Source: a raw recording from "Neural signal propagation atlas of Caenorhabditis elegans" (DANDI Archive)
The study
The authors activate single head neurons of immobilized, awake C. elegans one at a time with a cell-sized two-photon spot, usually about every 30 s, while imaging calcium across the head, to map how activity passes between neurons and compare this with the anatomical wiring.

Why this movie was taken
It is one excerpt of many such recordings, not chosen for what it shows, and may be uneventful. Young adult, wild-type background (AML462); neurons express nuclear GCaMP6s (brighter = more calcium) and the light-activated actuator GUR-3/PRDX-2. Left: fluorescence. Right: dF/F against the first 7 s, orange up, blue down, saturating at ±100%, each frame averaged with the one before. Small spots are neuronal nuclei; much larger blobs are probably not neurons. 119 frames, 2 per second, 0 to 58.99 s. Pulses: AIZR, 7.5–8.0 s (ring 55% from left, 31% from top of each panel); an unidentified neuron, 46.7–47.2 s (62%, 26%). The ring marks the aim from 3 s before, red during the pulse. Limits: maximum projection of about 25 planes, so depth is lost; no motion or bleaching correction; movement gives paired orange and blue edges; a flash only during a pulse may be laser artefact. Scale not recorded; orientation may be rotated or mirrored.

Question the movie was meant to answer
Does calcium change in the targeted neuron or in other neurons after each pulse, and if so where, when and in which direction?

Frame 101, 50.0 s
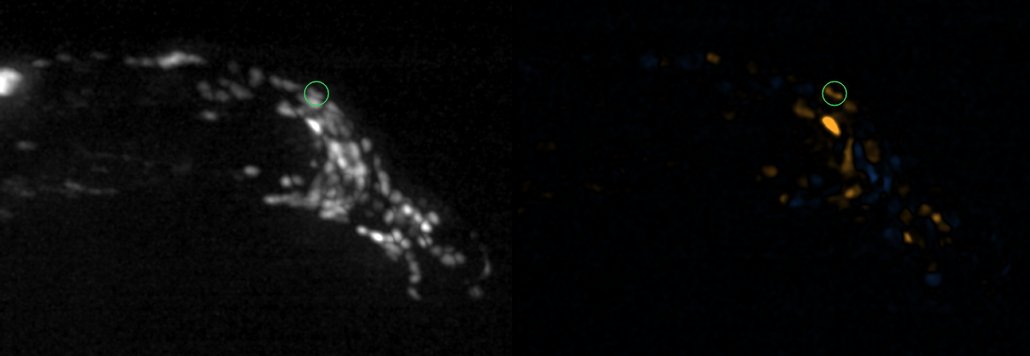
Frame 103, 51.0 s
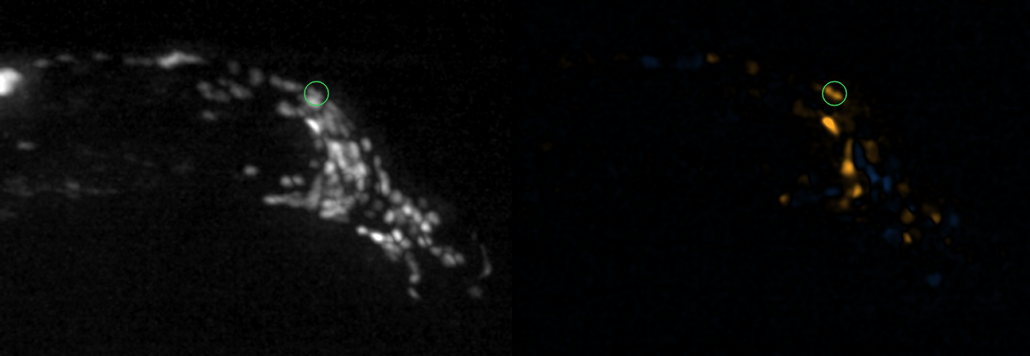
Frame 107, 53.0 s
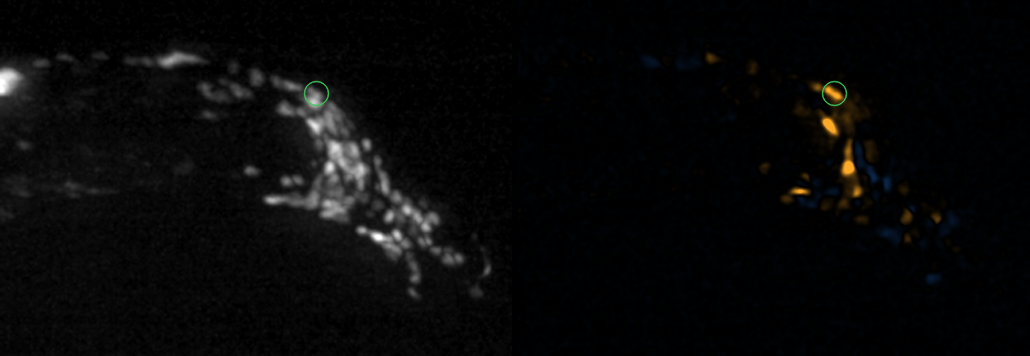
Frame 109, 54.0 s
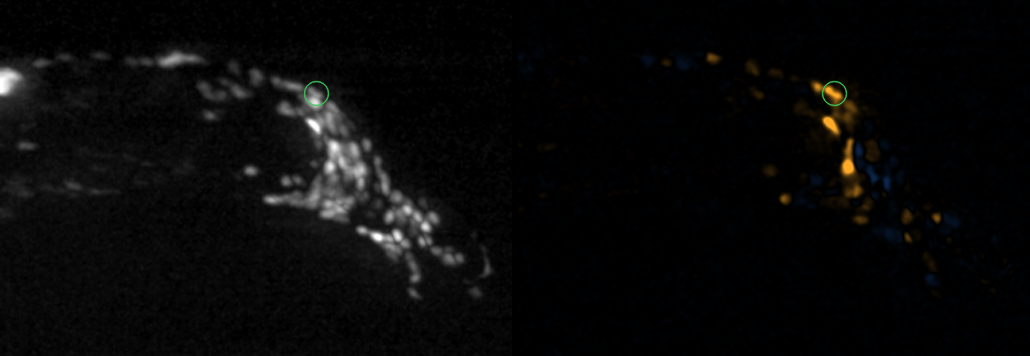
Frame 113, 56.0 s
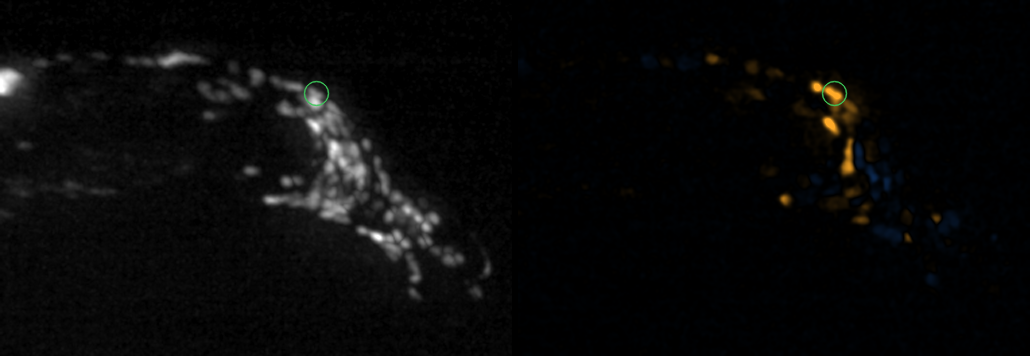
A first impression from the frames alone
Cells around the second aim rise one after another over several seconds. Frames: the target returns to baseline after the flash, rises from 48.5-49 s, then the nucleus on the side away from the nose (from about 51 s), the one on the inner margin (about 52.5 s) and a noseward patch that sharpens into a spot by 58.5-59 s. The first pulse was also followed by a small group of adjacent cells rising seconds apart. Known: GUR-3 with PRDX-2 is linked to light and hydrogen peroxide sensing, and the actuator is expressed in many neurons here. Inference: besides synapses or gap junctions, peroxide or heat made at the spot could spread and slowly recruit nearby actuator-bearing cells. Weak excitation at the edge of the spot could do the same. Recruitment set by distance rather than wiring would matter for reading any signal-propagation map.

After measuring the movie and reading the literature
Cells beside a stimulated neuron also brighten
After a laser pulse on one worm neuron, three of four nearby cells brightened over the next seconds along with nine of 83 farther cells, but their order in time could not be resolved, so no spreading signal is shown.

Stated first: the tests that would decide the cause (true 3D distance, cell identities and wiring, off-target pulses, many repeats) cannot be run on this projected excerpt. What follows is one pulse, with nine marked pulses from five worms as context.

After the second pulse the target and 3 of 4 nearby nuclei brightened and stayed bright, as did 9 of 83 farther nuclei, while six or seven dimmed. The worm was still. The posterior and noseward neighbours are separate peaks; the inner site may be blur. The same worm had 1-3 rising nuclei, and none near this aim, in windows clear of the recorded pulses, against 13 after this pulse. So the local rise is real and probably linked to the pulse.

The one-after-another order is not established. Onset intervals are about 3 s wide and overlap, and two fits and a threshold method give different orders. Far cells do not clearly lead or lag: 5 of 9 have onsets at or before the near median, but three of those drift before the pulse, and four of the remaining six are later in point estimate. Onset does not track distance significantly. The test has 81-92% power for waves of 0.03-0.06 s per pixel but 30% at 0.1, and three neighbours are too few to reveal a purely local wave.

Evidence for local recruitment deserves equal weight. The first pulse recruited 2 of 5 cells within 30 px and 0 of 82 beyond, one before its target. RMDVR and RIR pulses were followed by neighbour rises (6/8 and 4/5), and RIR onsets did follow distance, one nominal hit in five. Against it, ADER and ADLL responded with 0/9 and 0/3 neighbours. Across nine pulses the neighbourhood rank test gives p=0.26 by fraction and 0.062 by mean change.

I favour propagation through existing connections (about 45%), because a spot cannot directly drive the distant cells or make cells dim. Direct excitation of neighbours hidden in depth is close behind (about 30%). A coincident spontaneous event is about 12%; head-wide changes in windows free of recorded pulses are clear in one other worm. Diffusing peroxide or heat is about 7%: plausible from the actuator's proposed chemistry, without timing support here.

The source paper already tests neighbour activation and reports no response in most close neighbours, citing Extended Data Fig. 2i, which I could not see. What remains is one more example of a multi-cell response, not evidence of a new spreading mechanism.

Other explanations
1) Direct weak two-photon excitation of neighbours, possibly in depth, with network spread afterwards: about 30%. For: local groups after both main-movie pulses; a pulse-1 neighbour at 19 px crossed threshold at 2.0 s, before its target at 4.0 s; near and target onsets overlap. Against: ADER 0/9, ADLL 0/3; the paper's bleaching and 4 um z-shift tests. Not testable without depth or off-target pulses.
2) Coincident spontaneous event: about 12%. For: three far cells and one mid-head site drift before the pulse; worm 103 shows 6-12 nuclei up and 10-27 down in windows free of the recorded pulses. Against: this worm shows only 1-3 up in such windows. One pulse, so not excluded.
3) Spreading peroxide or heat, recruitment by distance: about 7%. For: pooled mean dF/F near aims p=0.062, RIR order, and the actuator's proposed peroxide link. Against: no distance order here. Simulated waves would be detected 81% and 92% of the time at delays of 0.03 and 0.06 s/px but only 30% at 0.1 s/px, so slow waves, or one confined to the 3 neighbours, are not excluded.
4) Blur or overlap: about 3% for the whole pattern, likely for the inner site. Remainder: mixtures.

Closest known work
Nearest: PMC10632145 (opened, passages): same data, tests neighbour activation, pooled result mostly none. What is left as new is only this single-pulse description, with time order unresolved.
PMC11228852 (TWISP; opened, passages): same actuator and method; AIYL stimulation with AIMR and AIML responses despite no known direct monosynaptic connections; actuator mechanism called unknown.
PMC9521893 (opened, passages): proposes that applied H2O2 diffuses through the neuron's membrane to act via PRDX-2 on GUR-3 or LITE-1; not light-made peroxide passing between neurons.
PMC4408612: not available. PMC6624016: not opened, abstract only, whole-brain motor-command dynamics.

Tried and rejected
Rejected as full explanations: motion and blur. Not resolved: onset order. An earlier three-pixel fit put two far nuclei at 48.5 and 48.75 s, inside the near range; the whole-nucleus fit shows far timing is mixed, so I no longer claim that far cells lead. Inconclusive: rank test pooled over nine pulses, p=0.26 (fraction) and 0.062 (mean dF/F); raw pool 25/92 near versus 66/566 far ignores spatial clustering. Weak: swapping the two aims of this movie, because their neighbourhoods overlap. Not possible here: true 3D distance, identities and wiring, off-target pulses, power series, scavenger, actuator-free or innexin-mutant neighbours.
Could processing create it? The maximum projection can merge depths and turn a distant-in-depth cell into a 'neighbour'. Smoothing over 1 px and 3 planes can cause bleed. The right panel averages two frames, so onsets were measured on the left panel. Gamma was undone, but 8-bit clipping limits bright nuclei. The excerpt stops 12 s after the pulse, with some rises unfinished.

